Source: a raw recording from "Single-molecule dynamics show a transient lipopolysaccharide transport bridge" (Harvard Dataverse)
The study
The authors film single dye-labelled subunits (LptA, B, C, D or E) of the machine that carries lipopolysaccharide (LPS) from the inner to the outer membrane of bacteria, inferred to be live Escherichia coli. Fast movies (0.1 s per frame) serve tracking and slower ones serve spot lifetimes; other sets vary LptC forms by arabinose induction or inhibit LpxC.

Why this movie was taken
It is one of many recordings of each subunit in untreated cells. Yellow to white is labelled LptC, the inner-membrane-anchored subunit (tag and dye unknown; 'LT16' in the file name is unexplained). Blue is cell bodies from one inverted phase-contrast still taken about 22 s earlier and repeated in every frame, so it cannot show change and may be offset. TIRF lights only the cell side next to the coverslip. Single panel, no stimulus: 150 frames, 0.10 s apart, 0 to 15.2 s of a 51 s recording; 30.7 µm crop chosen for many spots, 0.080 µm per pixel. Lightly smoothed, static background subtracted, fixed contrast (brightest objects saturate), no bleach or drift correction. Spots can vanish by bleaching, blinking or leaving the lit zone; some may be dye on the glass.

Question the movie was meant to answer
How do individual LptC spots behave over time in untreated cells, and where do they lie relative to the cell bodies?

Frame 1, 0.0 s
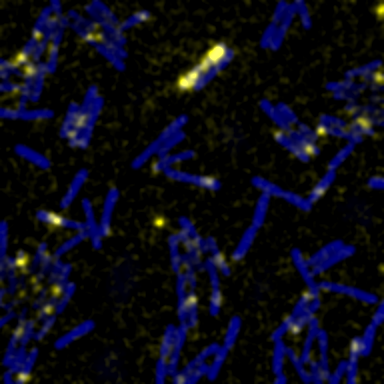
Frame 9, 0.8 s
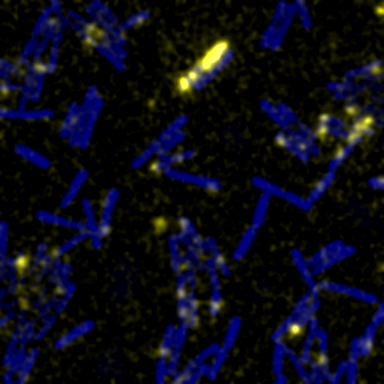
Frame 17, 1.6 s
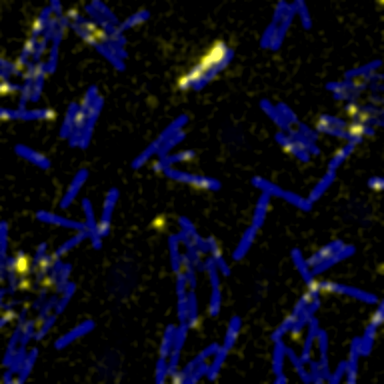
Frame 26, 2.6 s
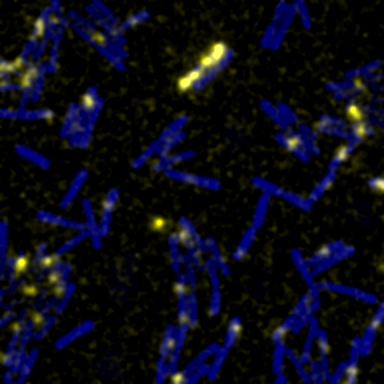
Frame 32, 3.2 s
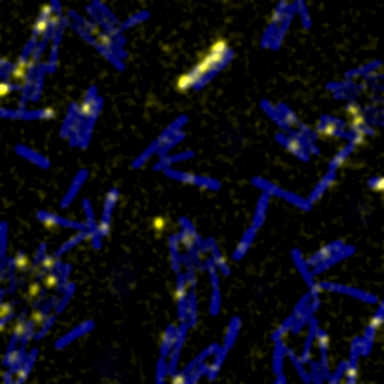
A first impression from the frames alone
Detectable LptC is a cell-by-cell mosaic with sharp limits inside apparently continuous outlines. Frames: spots visit the lower branch and upper arm of the kinked chain, but the connecting arm stays dark. The lone cell shows spots only toward one end. The isolated rods beside the crowded lower-left group and at the left never show a clear spot. Knowledge: an inner-membrane protein cannot cross a finished septum. Inference: some outlines are chains of separated sister cells, and sisters differ strongly in labelled LptC, through uneven dye entry, tag expression or partitioning. Unequal lit contact with the glass is an alternative. If labelling is all-or-none per cell, spot counts pooled over cells would mislead.

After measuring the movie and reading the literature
Patchy cell labelling, mostly within chance limits
In this 15-second film the glowing LptC protein shows up in some bacteria and not in their neighbours, but at any one moment the spots are spread over the cells about as chance would spread them, and only three hand-picked pinch points in one chain look like limits that spots do not cross.

LptC is anchored in the inner membrane, so a labelled molecule should roam one cell and stop where a finished septum closes it off (established knowledge). The first reader saw lit and dark stretches inside continuous outlines and proposed separated sisters with strongly unequal labelling.

The test that idea most needs, a stain for septa, cannot be run. The nearest test came out against the general claim: 12 of 23 necks found automatically in this movie were crossed by spots, at the same rate as cell midlines (10.5% against 11.6%). What survives is narrow. Three hand-picked necks in the kinked chain had no crossing near 61 localisations, and in the lower branch light falls to background within one spot width beside a constriction. These look like separate cells in a chain; closure of the necks is inferred.

Other places weaken the pattern. The lone rod lights at one end, but a single molecule would stay in that half with probability 0.34-0.83 with no barrier. The connecting arm has faint signal. One of the two isolated 'dark' rods shows a bright spot in frame 8 alone, so it was lit and labelled.

Are cells unequally labelled? At any instant each spot is a different molecule, and single-frame counts fit chance in 22 of 24 frames from six movies, including 4 of 4 here. That test has few spots per frame and undercounts crowded cells. Over 15 s, tracks are spread more widely than chance: here 30 segments had none against 21.5 expected even with gaps to 2 s merged, and 26 against 3.4 with little merging. Excess zeros hold in 4 of 6 movies at the lenient setting. Repeated returns of one molecule inflate these numbers by an unknown amount. Most dark segments stay dark: 4 of 25 lit up in the second half. Rare saturated cells are beyond chance.

So sparse sampling, with a median of 0.31 visible molecules per segment, is the best single account, at about 60%; real labelling spread and uneven contact with the glass remain open. Strong sister asymmetry has no support, but sisters were never identified. Averaging over 15 s also turns one persistent molecule into a lit stretch.

The record does not discuss this; the paper could not be opened. The nearest opened paper describes deliberate sparse dye labelling, 2-3 molecules per E. coli cell (PMC6536506). Little is left as new. A septal stain, a dense membrane label in TIRF and the full 51 s would decide it.

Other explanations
1. Real cell-to-cell labelling spread (dye entry, expression, damage), graded or all-or-none: about 20% as the main cause. For: excess zero segments in 4 of 6 movies, persistence of dark cells, rare bright cells. Against: 22 of 24 snapshots fit chance; 1 of 2 'unlabelled' rods held a molecule; counts are graded.
2. Strong sister asymmetry by partitioning, beyond chance: about 5%. Sisters were not identified. Track density of segments 2-3.5 µm apart is not clearly anticorrelated in any of 6 movies (main 0.09, p 0.11); C3 is -0.36 at 0.5-2 µm, 26 pairs, with no p value computed.
3. Uneven contact with the glass in TIRF: about 15%; untestable without a dense membrane label. For: dim localisations in the connecting arm; dimmer spots in low-count segments (rho 0.54 in main, 0.25-0.79 elsewhere), confounded by noise peaks and overlap. Against: one full-brightness spot in a dark rod; dark cells have too little autofluorescence to report contact.
4. Slow or bound molecules with no septum: enough for the lone rod. One molecule would stay in that half with probability 0.83-0.34 for D 0.02-0.2 µm²/s. Necks crossed as often as midlines in main favours this over septa for most outlines.
5. Bleaching: about 20% fall in mean and 8 of 73 lit segments emptying; earlier light history unknown.
6. Display and excerpting: long projections turn one persistent molecule into a 'lit' stretch (lone rod), and clipping at zero with a fixed contrast hides faint signal (connecting arm). The spot-rich crop biases density. The pre-movie phase still may be offset (central fork). None moves a dark stretch several µm long in the chain.

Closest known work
PMC6536506 (opened), the nearest: HaloTag counting of RecB/RecC in E. coli. Same: few labelled molecules per cell; low dye gives 'under-labelling' with 2-3 molecules on average, proposed for live tracking; envelope limits dye entry. Differs: cytoplasmic proteins, fixed cells, no chains or necks. Left as new: only that Lpt movies show the same sparse regime, and that snapshot counts fit chance.
PMC4990281 (not opened; abstract): theory of low-copy partition noise; no imaging.
PMC3485324 (not opened; abstract): TetA-YFP inner-membrane diffusion in E. coli; no chains.
PMC5147803 (not opened; abstract): confined TonB and FepA single-molecule motion in E. coli; relevant to confinement without a septum.
PMC4458516 (opened for compartment terms): nothing matching in the passages returned.

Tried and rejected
Neighbour flux correlation (rho 0.43): inflated by bleed-through, not significant with localised tracks 2-3.5 µm apart in main. Spot brightness against count as a contact test: confounded. Dark-to-lit count of 6 of 22 at the loose threshold: replaced by 4 of 25 at the strict one. Crude diffusion coefficients from multi-molecule outlines: mislinked, unused. The inference that phase necks are generally closed septa: not supported by the systematic test. Watershed merges some side-by-side cells and may split others, so per-segment numbers are approximate. The rest of the 51 s recording was not available.

